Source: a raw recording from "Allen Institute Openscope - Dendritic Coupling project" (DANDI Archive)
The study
Two depths of a visual cortical area are imaged at once in awake, head-fixed mice free to run on a wheel, to ask whether coupling between distal apical dendrites and somata depends on how well visual input matches predictions. Mice were habituated to Gabor sequences and natural movies, whose patterns were violated in later sessions.
This movie: female mouse 621603 (Rbp4-Cre;Camk2a-tTA;Ai93, 160 days), anteromedial visual area, two-photon GCaMP6f in layer 5 pyramidal neurons; brightening reports calcium rises. Left: nominal 20 µm, aimed at apical dendrites. Right: nominal 300 µm, aimed at cell bodies. Contrast is fixed but set separately per panel; bright cells may ghost across panels. Recorded at 10.7 Hz, motion-corrected and denoised by the authors, 3 raw frames averaged per frame, panels shrunk; 160 frames, 0 to 44.41 s. Scale not recorded; orientation may be rotated or mirrored. Habitual forward movies: 'worms' 0.8-9.8 s, 'Touch of Evil' 10.8-19.8 and 20.8-29.8 s, 'worms' 30.8-39.8 s, 'flower' from 40.8 s; blank screen for 1 s between. Running speed is listed as 0 throughout.
Question: what calcium activity, if any, appears in each plane, and does it relate to the other plane or to the movies?

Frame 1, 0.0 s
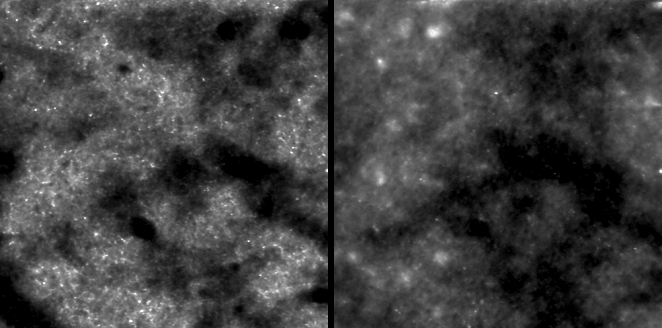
These layer 5 pyramidal neurons each span the cortical depth, with a soma deep down and an apical trunk that branches into a tuft just under the pia. In other work, basal and perisomatic inputs largely carry feedforward drive, while the tuft receives feedback from higher areas. Back-propagating spikes and dendritic calcium spikes link the two compartments. GCaMP6f reports the resulting calcium entry, rising within tens of milliseconds and decaying over several hundred. The experiment asks whether tuft and soma stay coupled when visual input matches or violates expectation; here the mouse will see only familiar movies, so this is a baseline for the predicted case.

In the superficial plane, fine puncta and short segments pack the neuropil, as expected of tuft branches cut in cross-section. The dark ovals and bands are probably blood vessels, which lack indicator. In the deeper plane, a few soft, rounded bright patches are probably somata in a hazy neuropil, and the broad dark branching zone is probably the shadow of overlying vessels, which could hide active cells.

The mouse is stationary and the first movie has not begun. No cell stands out as strongly active, but one frame cannot separate resting fluorescence or indicator level from an ongoing transient.

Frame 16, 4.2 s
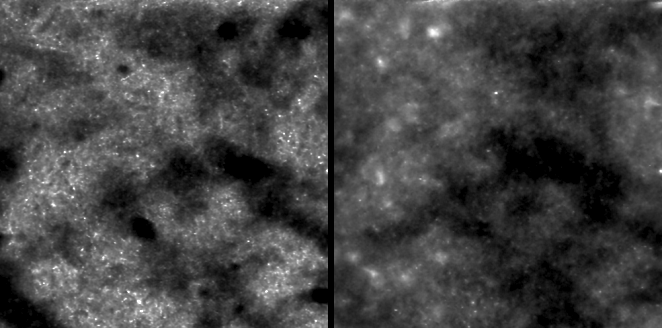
One layer 5 neuron in the deep plane fired, probably a short burst of spikes that opened voltage-gated calcium channels. Its rounded soma, already the brightest there, flared at 0.6-0.8 s, was still raised at 1.4 s and was near its starting level by 2.2-2.8 s, consistent with calcium clearance plus GCaMP6f decay. The rise was visible before 'worms' began at 0.8 s, so it was probably spontaneous rather than evoked by the movie.

A second source, cut by the field's edge, was bright at 1.4-1.7 s and gone by 2.2 s. A thin process joined to a faint rounded body, perhaps another cell with its dendrite, brightened briefly at 2.2 s, dimmed within about 0.8 s, and was rising again at 4.2 s. These events followed movie onset, but single events do not establish a response.

In the superficial plane, a small irregular patch nearly above the active soma brightened at 0.6-0.8 s and was fading by 1.1 s. It was faintly visible before the soma fired and is neither round nor exactly overhead, so it is more likely a real dendritic tangle, perhaps that neuron's tuft invaded by back-propagating spikes, than a ghost of the soma; ghosting cannot be fully excluded. The rest of the tuft neuropil showed no coordinated change.

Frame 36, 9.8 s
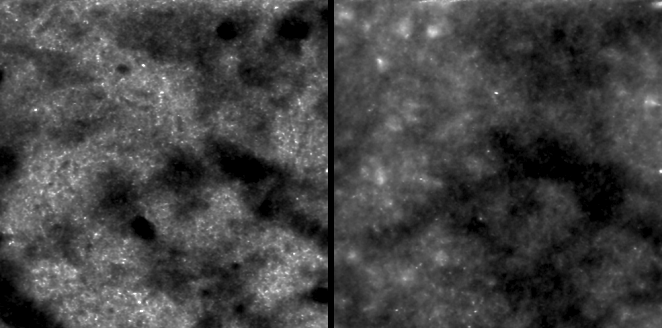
The layer 5 somata in view stayed mostly quiet through the rest of "worms". The cell that flared at 0.6 s remained near its later baseline, with no second transient, so nothing yet ties its firing to this familiar movie. Sparse firing is typical of awake cortex, although isolated spikes may be too small to see here: in simultaneous recordings in visual cortex, often fewer than 10% of single spikes were detected under population-imaging conditions [PMC8060029].

The thin deep process that flashed at 2.2 s fired again. It peaked at 4.5 s together with the rounded body it joins, had lost most of that signal by 4.7 s and was back to baseline by about 5.3 s. Two brief, separate transients fit short bursts followed by ordinary GCaMP6f decay. A different source, cut by the field's edge, brightened at 6.1-6.4 s and then declined over about a second. Neither event recruited its neighbours.

In the superficial plane, clusters of bright tuft puncta thinned out gradually, while a few others became more distinct. That mixture probably reflects a small axial shift of the tissue rather than falling dendritic calcium. No superficial change clearly matched these deep transients, so this interval offers little test of soma-tuft coupling.

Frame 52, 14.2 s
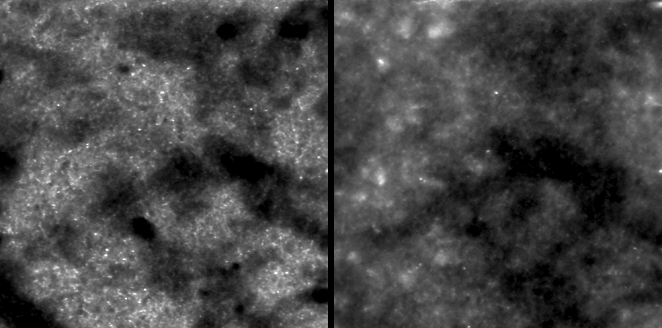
One layer 5 cell, or a compact cluster of processes, probably had a small calcium transient in the deep plane. A soft patch beside the vessel shadow began to brighten at 10.6 s, peaked at 10.9 s and was near its earlier level by 11.4 s. That time course fits a brief burst of spikes followed by GCaMP6f decay. The rise started around the end of the blank screen and peaked in the first sample after "Touch of Evil" began at 10.8 s. It could be spontaneous, an off-response to the end of "worms" or the start of an onset response; one event at this sampling cannot separate these.

The other deep somata kept nearly steady brightness through the first 3.4 s of "Touch of Evil", so no broad onset response is visible in this familiar movie.

The tuft plane showed no coordinated rise around the deep transient. At 13.0 s, however, a thin line of beaded dendrite lit up and had faded by 13.6 s, with no deep source active at the time. It is a clear tuft event without a visible somatic partner. Its cell may have its soma outside the deep field, or calcium may have entered only locally. The other puncta changed piecemeal, again suggesting slight axial drift.

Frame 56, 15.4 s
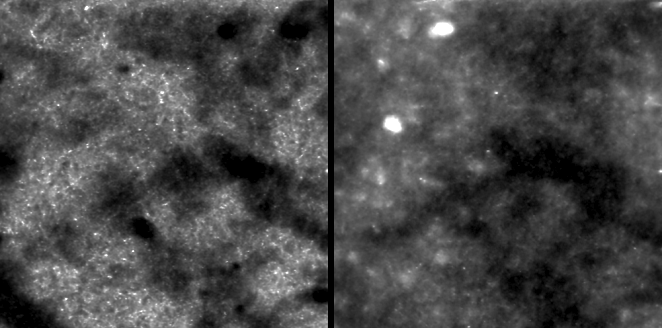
Several layer 5 neurons fired within about half a second of each other, about 4 s into "Touch of Evil". The soma near the field's edge jumped between 14.5 and 14.8 s and stayed saturated, with a small source beside it lit only briefly. A compact source beside the vessel shadow flashed at 14.8 s and faded. Another soma began rising at 15.1 s and was saturated by 15.4 s, suggesting continued spiking. Most somata stayed unchanged.

Short dendritic segments scattered through the tuft plane lit up at 14.8 s and largely faded by 15.4 s, when another segment appeared. Their thin shapes, mismatched positions and decay while the first soma stayed bright argue against ghosting. This is the clearest coincidence between planes so far. It could reflect back-propagating spikes, dendritic calcium spikes or shared input, but no segment can be traced to a soma, and 0.28 s sampling cannot order these events.

A movie feature may have driven this cluster, as may a spontaneous network event. The same clip reaches this scene again near 25 s, offering a test.

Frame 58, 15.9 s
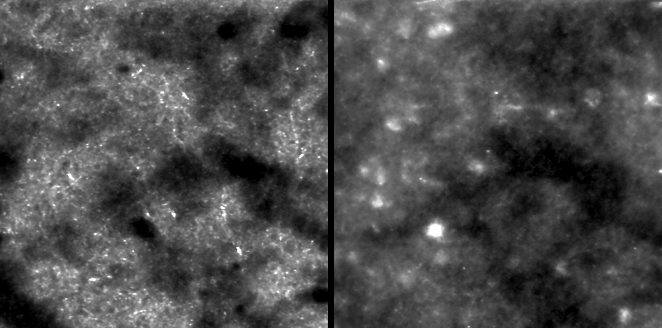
A second, larger group of layer 5 neurons has become active as the first goes quiet, so activity is passing between cells rather than persisting in one set. The two somata saturated at 15.4 s dimmed steeply by 15.9 s, as expected of GCaMP6f once spiking stops. A different soma beside the vessel shadow began to rise at 15.6 s and was saturated by 15.9 s, probably after a burst. Several smaller deep sources and a thin process also brightened, though many somata did not.

In the tuft plane, a few dendritic segments lit at 15.6 s and more by 15.9 s, scattered across the field. Their shapes and positions do not match the brightest soma, so ghosting is unlikely. This is a second coincidence between planes, stronger than that at 14.8 s, but both began rising in the same frame, so neither can be said to lead.

Successive groups could follow changing scene content or a spontaneous network event; the repeat should reach this point near 25.6-25.9 s.

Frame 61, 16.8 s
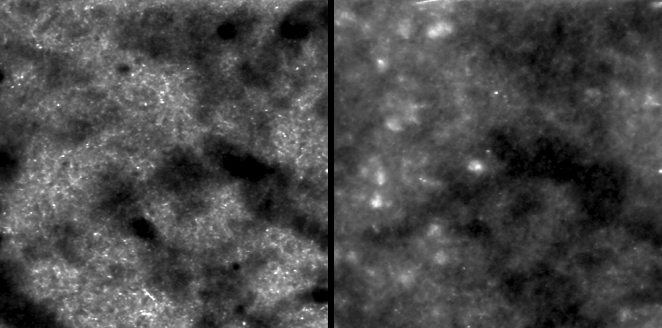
The synchronous episode is ending: most of these layer 5 cells have stopped bursting and are clearing calcium. The strongly active soma was still saturated at 16.2 s, then fell steeply and was only a dim patch by 16.8 s, while most of the smaller deep sources and the thin process had faded by 16.2 s. The tuft segments had lost roughly half or more of their signal by 16.2 s and were near baseline by 16.5 s, ahead of the brightest soma. Thin dendrites, with more membrane per volume, probably clear calcium faster, but saturation hides the start of that soma's decline, and these segments may belong to other cells.

Not everything is silent. Two deep sources, one beside the vessel shadow and one nearer the field's side, which had both been raised since 15.9 s, brightened further between 16.5 and 16.8 s, suggesting another short burst in each. In the tuft, a new group of at least three thin segments lit up in the same sample, away from the earlier ones. They could be driven by one of these two cells, but the source beside the shadow fired at 10.9 s without any of them, which weakens a link to that cell. Local dendritic calcium entry, or back-propagation from a soma outside the deep field, remains possible.

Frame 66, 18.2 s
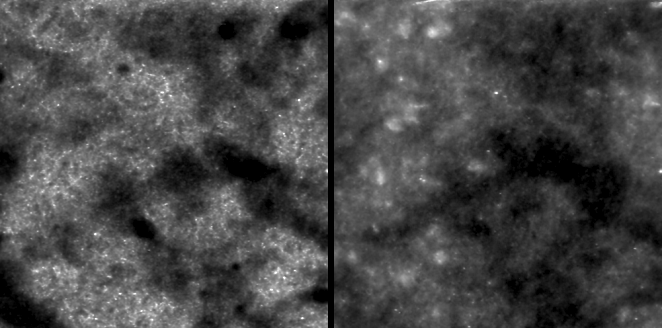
The population has dropped back to sparse firing, with one new burst as the earlier cells finish clearing calcium. The source beside the vessel shadow, bright at 16.8 s, had lost over half of its rise by 17.0 s and settled by 17.6 s; the second deep source that brightened with it followed the same course. Both declines fit GCaMP6f decay after a few spikes. The tuft segments lit at 16.8 s were still visible at 17.0 s and gone by 17.3 s, so their calcium entry was brief and outlasted a single sample.

At 17.6 s a compact, round source lit up abruptly in the deep plane, stayed bright at 17.9 s and was nearly gone by 18.2 s. It is smaller than the neighbouring somata, so it may be the apical trunk of a deeper cell cut in cross-section. A source near the field's corner brightened in the same frame but faded sooner.

Two small tuft spots brightened and faded with the compact source over the same three samples. One lies about a soma's width from the point above it and the other far away, so ghosting is unlikely for either. If the source is a trunk, these could be its branches, but one shared event cannot show it. The repeated clip reaches this point near 27.6 s.

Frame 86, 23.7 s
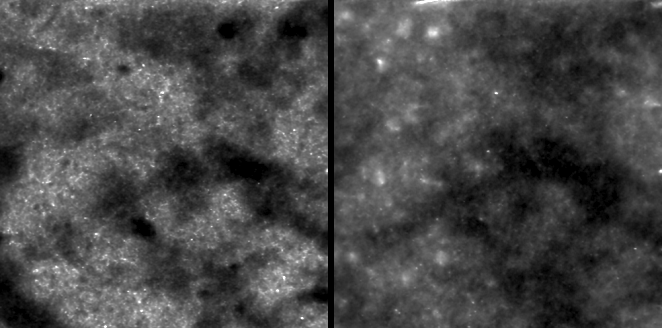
A layer 5 cell and many tuft branches fired together during the blank screen, the most extensive tuft event so far. An irregular deep soma with a short process, slightly raised beforehand, was saturated at 20.4-20.7 s and near its earlier level by 21.2 s. A smaller source elsewhere flashed at 20.4 s alone. In the tuft, at least seven segments, several strung along the same beaded paths, began to rise at 20.1 s, peaked at 20.4 s and were nearly gone by 20.9 s. They share one time course and spread across the superficial field, far from the soma's position, so they are not ghosts. One cell's tuft flooded by calcium, through back-propagating spikes or a dendritic spike, is a plausible reading. The tuft was already rising when the larger soma was not, but the smaller source also led, so tuft priority is unproven.

The film had ended at 19.8 s, and a source cut by the field's corner lit at that moment and faded by 20.9 s. These could be off-responses or spontaneous; nothing like this followed the end of "worms".

The repeat then began quietly. No broad onset response follows 20.8 s, matching the start of the first showing, though shared silence is weak evidence of reliable coding. One short tuft segment was bright at 22.9-23.2 s with no somatic burst, fitting local calcium entry or input from a soma outside the field. The critical scene is still ahead.

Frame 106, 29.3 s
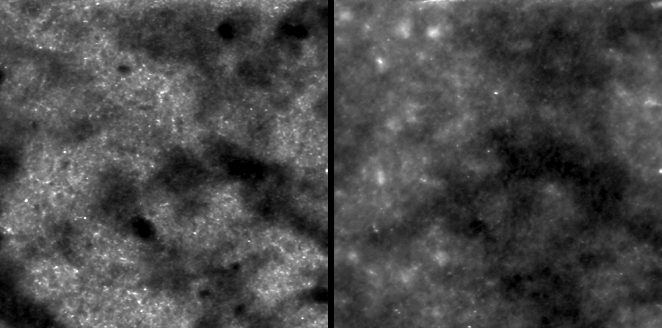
The repeat of "Touch of Evil" did not bring back the synchronous episode of the first showing. Instead, one layer 5 source beside the vessel shadow, probably a soma, fired two separate short bursts. It brightened at 24.6 s, fell back by 24.9-25.4 s, and flared more strongly at 25.7 s before returning to its earlier level within about 0.3-0.6 s. It is the same source that rose at 15.9 and 16.8 s in the first showing, roughly 5-6 s into the clip, and the 25.7 s burst also comes 4.9 s in. A weak scene preference remains possible, but it also fired at 10.9 s, so chance is a fair alternative. None of the somata saturated at 14.8-16.2 s became active here.

A short curved tuft segment was bright at 25.1-25.4 s and gone by 25.7 s, so its calcium fell just before the second somatic burst and the two do not coincide. A source cut by the field's edge flashed at 27.4-27.9 s without tuft activity. The compact source seen at 17.6 s stayed silent through the matching moment near 27.6 s.

The earlier episode therefore looks more like a spontaneous network event, or a response that varies strongly between repeats, than a reliable response to the film.

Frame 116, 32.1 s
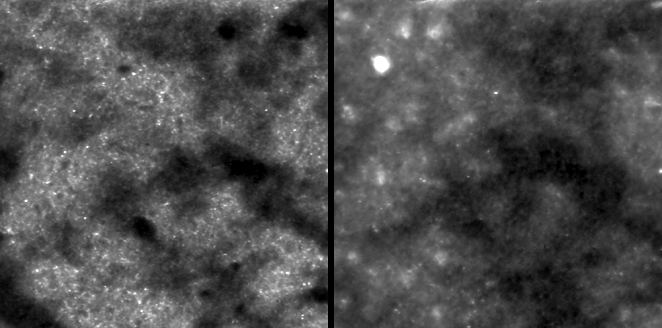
One layer 5 neuron in the deep plane has just fired strongly, probably a burst of several spikes. Its soma stayed near its resting level through 31.6 s, began to brighten at 31.8 s and was saturated across its rounded cell body at 32.1 s. A smaller, speckled source near the field's edge followed the same course, so the two may share input, and a neighbouring soma flared modestly at 31.8 s. An elongated patch between them and the vessel shadow rose modestly. The other somata changed little.

The burst came about 1.3 s into the second "worms", too late for a prompt onset response. No matching flare was noted near 2.1 s in the first showing, so a reliable response to this scene looks unlikely, though spontaneous firing and variable visual drive remain possible.

In the tuft plane, a short row of puncta brightened from about 31.0 s, was brightest at 31.3 s and faded gradually through 32.1 s. It rose before the somatic burst and was falling as the soma fired, so the two look unrelated. A faint, small spot nearly above the soma appeared at 32.1 s; it could be a dendrite of that cell or a weak ghost. No other tuft segment clearly joined the burst, but the cell's tuft may lie outside this thin plane.

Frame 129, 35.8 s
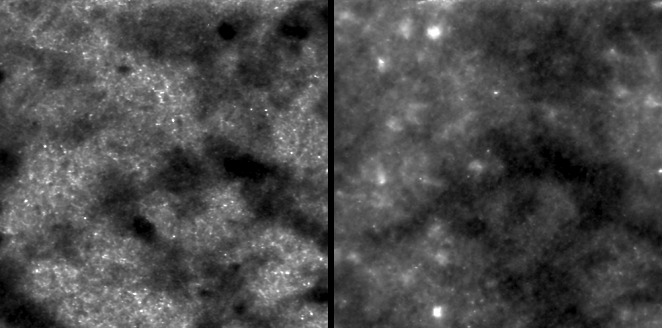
Layer 5 neurons are firing one after another, and two of these bursts coincide with calcium in the tuft. The soma that burst at 32.1 s fell steeply by 32.7 s, leaving a small bright core, while a nearby soma began rising. This second soma, the same cell that flared at 0.6 s, was saturated from 33.0 s and still bright at 35.8 s, slow enough to suggest continued spiking. With it, an irregular tuft cluster nearly above it lit at 33.0-33.5 s. The cluster includes the patch that lit with this cell at 0.6 s and had faded by 33.8 s although the soma was still saturated. A repeat pairing of this kind, with an early fade and smaller segments lighting away from the soma, favours a real dendrite of this cell over a ghost. A similar patch also lit at 14.8 s beside a neighbouring burst, so the assignment is not certain.

A different deep source, above the vessel shadow, rose at 33.5 s, peaked at 33.8 s and was half down by 34.1 s. Four thin tuft segments, including a converging pair, followed the same rise and peak and faded faster. They lie away from the point above it. Back-propagating or dendritic calcium spikes are plausible.

A compact source near the opposite edge was saturated by 34.6 s, largest at 34.9 s and falling by 35.8 s. No comparable bursts occurred 2.4-5 s into the first "worms", so reliable movie drive looks unlikely.

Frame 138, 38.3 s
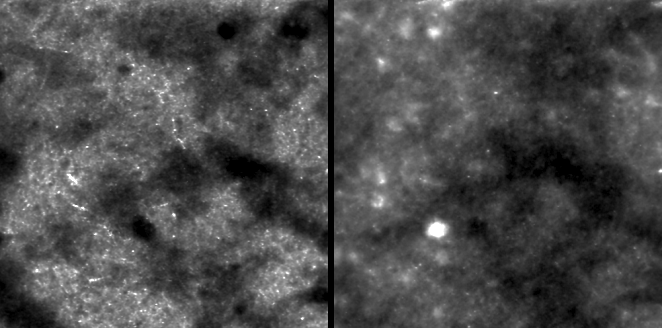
One layer 5 neuron is bursting strongly while calcium rises in several tuft branches, and both sides of this pairing have been seen before. Its soma, beside the vessel shadow, was at rest at 37.4 s, bright by 38.0 s and saturated at 38.3 s. It is the cell that burst at 15.9-16.2 s. Over the same samples, thin tuft segments appeared and strengthened on several sides of the point above it, and at least three of them are segments that also lit at 15.6-15.9 s. Other segments active in that earlier, mixed episode stayed dark now.

The same branches lighting with the same soma 22 s apart is what one neuron's own tuft would do, invaded by back-propagating spikes or a dendritic calcium spike. Shared input to two cells remains possible, because the connecting trunk is not in view. Further segments joined this time, some along the same line, so more of the tuft was engaged or crossed the plane. Soma and tuft rose in the same sample, leaving the order unresolved.

A source cut by the deep field's edge lit earlier, at 37.4-38.0 s, and was fading by 38.3 s, so the tuft tracks the bursting soma better. Before this, the compact source and patch active at 35.8 s dimmed. A ring-shaped soma, probably with an indicator-free nucleus, brightened at 36.3 s and again at 38.0-38.3 s; it was also raised at 15.9 s, hinting at shared drive.

No matching burst was noted about 7 s into the first "worms", so reliable movie drive remains unsupported.

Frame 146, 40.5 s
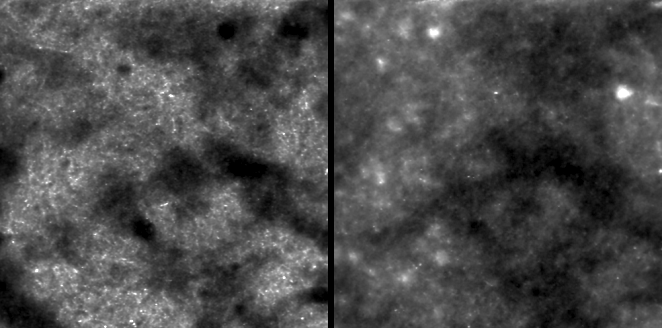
The strongly bursting layer 5 neuron has stopped firing and is clearing calcium: its soma was still saturated at 38.5 s, falling at 38.8 s and less than half its peak rise by 39.1 s. Most of the tuft segments lit alongside it had faded by more than half by 38.5 s and were near baseline by 38.8 s, ahead of the soma. That fits faster clearance in thin branches, or a tuft event ending before somatic spiking did. A small deep source flashed at 38.5-39.1 s.

A new tuft event followed. At 39.4-39.7 s, four separate short segments, one of them beside a small vessel, brightened together; three had faded by 39.9-40.2 s, while the one beside the vessel stayed partly lit. None belongs to the branches that had just fired. A deep source cut by the field's edge flashed at 39.7 s, one sample after the tuft segments rose, and could be their soma or a coincidence. A cell outside the deep field, or local dendritic calcium entry, is equally possible.

A different soma was close to rest at 40.2 s and saturated at 40.5 s, during the blank. "Flower" cannot have evoked this burst; it may be spontaneous or an off-response to "worms". No tuft segment clearly joined it.

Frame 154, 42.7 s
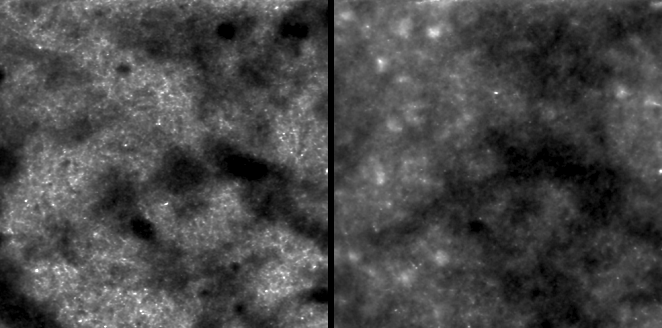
The layer 5 neuron that burst during the blank peaked around the switch to "flower" and then cleared its calcium. Its soma was larger and still saturated at 40.8 s, so spiking probably continued beyond 40.5 s. By 41.3 s it had shrunk to a bright core, and it then dimmed more slowly to a faint patch by 42.7 s. That fast fall with a slower tail fits GCaMP6f decay after firing stops, perhaps with a few late spikes.

The new movie drew no broad onset response: most somata held steady. A small deep source flickered at 41.6 s, and a faint patch near the bursting soma appeared at 41.9 s; both were brief and weak.

In the tuft plane, no extended branch lit and faded with this soma, even at its peak; two tiny spots nearby brightened weakly for a sample or two. The short segment beside a small vessel, active at 39.4 s, stayed partly lit and brightened again at 41.9-42.2 s while the soma dimmed, so it has another source, and its former companions stayed dark. This strong burst therefore has no clear tuft partner, although its tuft may lie outside this thin plane. In V1, about 40% of somatic transients were estimated to fail to reach the distal tuft [PMC6974354], so a burst confined to the soma and lower dendrite is also possible.

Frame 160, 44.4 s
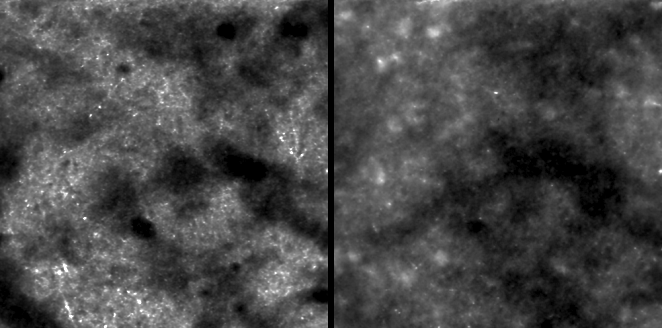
A layer 5 soma and a recurring set of tuft branches became active together about 2.5 s into "flower". At 43.3 s several tuft segments, including a pair of converging branches, were near their peak while the soma, just above the vessel shadow, had reached little more than a third of its own. It peaked at 43.6 s and was near rest by 44.1 s. This is the soma that fired at 33.8 s, and the converging pair and two other segments are those that lit with it then. One of the pair also lit when this soma rose modestly at 15.9 s. Three joint events make it likely that these branches belong to this cell, although the trunk is not in view.

The branches also faded faster than the soma. A signal that rises and falls sooner in thin branches fits faster calcium kinetics there, so the apparent tuft lead need not mean that a dendritic spike began the event, though it could.

Another deep source peaked at 44.1 s. At 44.4 s a different set of tuft segments lit brightly as that source was falling and with no strong soma alongside; the recording ends there, so their course and any late partner are unknown.

Across the recording, then, activity is sparse. Particular somata and branches pair repeatedly, while other bursts and tuft flashes have no visible partner. "Flower" played only once, and the repeated clips brought no clear repeat, so movie drive remains unsupported.

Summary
Layer 5 pyramidal neurons link deep somata to superficial tufts. In other work, feedforward drive arrives largely near the soma and feedback in the tuft, with back-propagating and dendritic calcium spikes joining the two; GCaMP6f reports the resulting calcium.

Here the somata fired sparsely, in transients lasting from under a second to about three. One cell fired at 0.6 s, before any movie, and activity then stayed low until a synchronous episode at 14.5-16.8 s, when successive groups of somata burst and scattered tuft segments lit at 14.8 and 15.6-15.9 s. At 20.4 s, during the blank, a deep cell and at least seven tuft segments fired together. The film's repeat from 20.8 s brought mainly one deep source, at 24.6 and 25.7 s. During the second "worms", somata burst at 32.1, 33.0, 33.8 and 38.0-38.5 s, the last three with tuft branches. Another burst at 40.5-40.8 s, beginning in the blank, had no clear tuft partner. During "flower", tuft and soma were active together at 43.3-43.6 s, and a different tuft set lit at 44.4 s.

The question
Both planes show calcium activity: brief somatic transients below, and short-lived signals in thin dendritic segments above. The two are related. The extent of activity in the planes rises and falls together, best at zero delay within the 0.28 s sampling. More tellingly, particular tuft branches return with particular somata: one pairing at 15.6-15.9 and 38.0-38.3 s, another at 33.8 and 43.3-43.6 s (and partly at 15.9 s), and a patch over a third soma at 0.6 and 33.0-33.5 s. Most somata that saturated left little or no imprint above them, so ghosting does not explain the thin, displaced branches. These branches probably belong to those cells, although no trunk is visible to prove it.

Coupling is not complete. Somata burst without a clear tuft partner at 32.1 and 40.5-40.8 s, and tuft segments lit without a visible soma at 13.0, 22.9 and 25.1 s and, less certainly, at 44.4 s. A thin plane and a limited deep field can produce both. In V1, tuft events were widespread and highly coupled to the soma, but about 40% of somatic events were estimated to be lost before the distal tuft, and coupling did not depend on visual stimulation [PMC6974354]; the pattern here in an anteromedial area is compatible with that.

Movie drive is unsupported: no broad onset response appeared, several events fell in blanks, and neither repeated clip reproduced its earlier activity beyond chance. Two showings per clip cannot exclude weak or variable responses.

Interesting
First, the same branches lit with the same soma 10 s and 22 s apart. I am confident of the recurrence and fairly confident that it reflects single neurons; correlated input to two cells is the alternative. Sparse labelling with volumetric imaging could trace each branch to its soma.

Second, activity passed between cells at 14.5-16.8 s: two somata dimmed as another saturated. This could be a network event or an arousal change without running. I am confident of the succession, unsure of its cause. Pupil and facial recordings, plus many repeats, would test it.

Third, the branches were faster than their soma: at 33.8 and 43.6 s, where the soma was barely saturated, most had lost more of their signal one sample after the peak, and at 43.3 s they were near peak while the soma was still rising. Thin branches may simply gain and clear calcium faster, or tuft events may begin and end earlier. Confidence in the faster decay is moderate, in a true lead low. Faster imaging of identified cells, with somatic patch recording, could separate these.

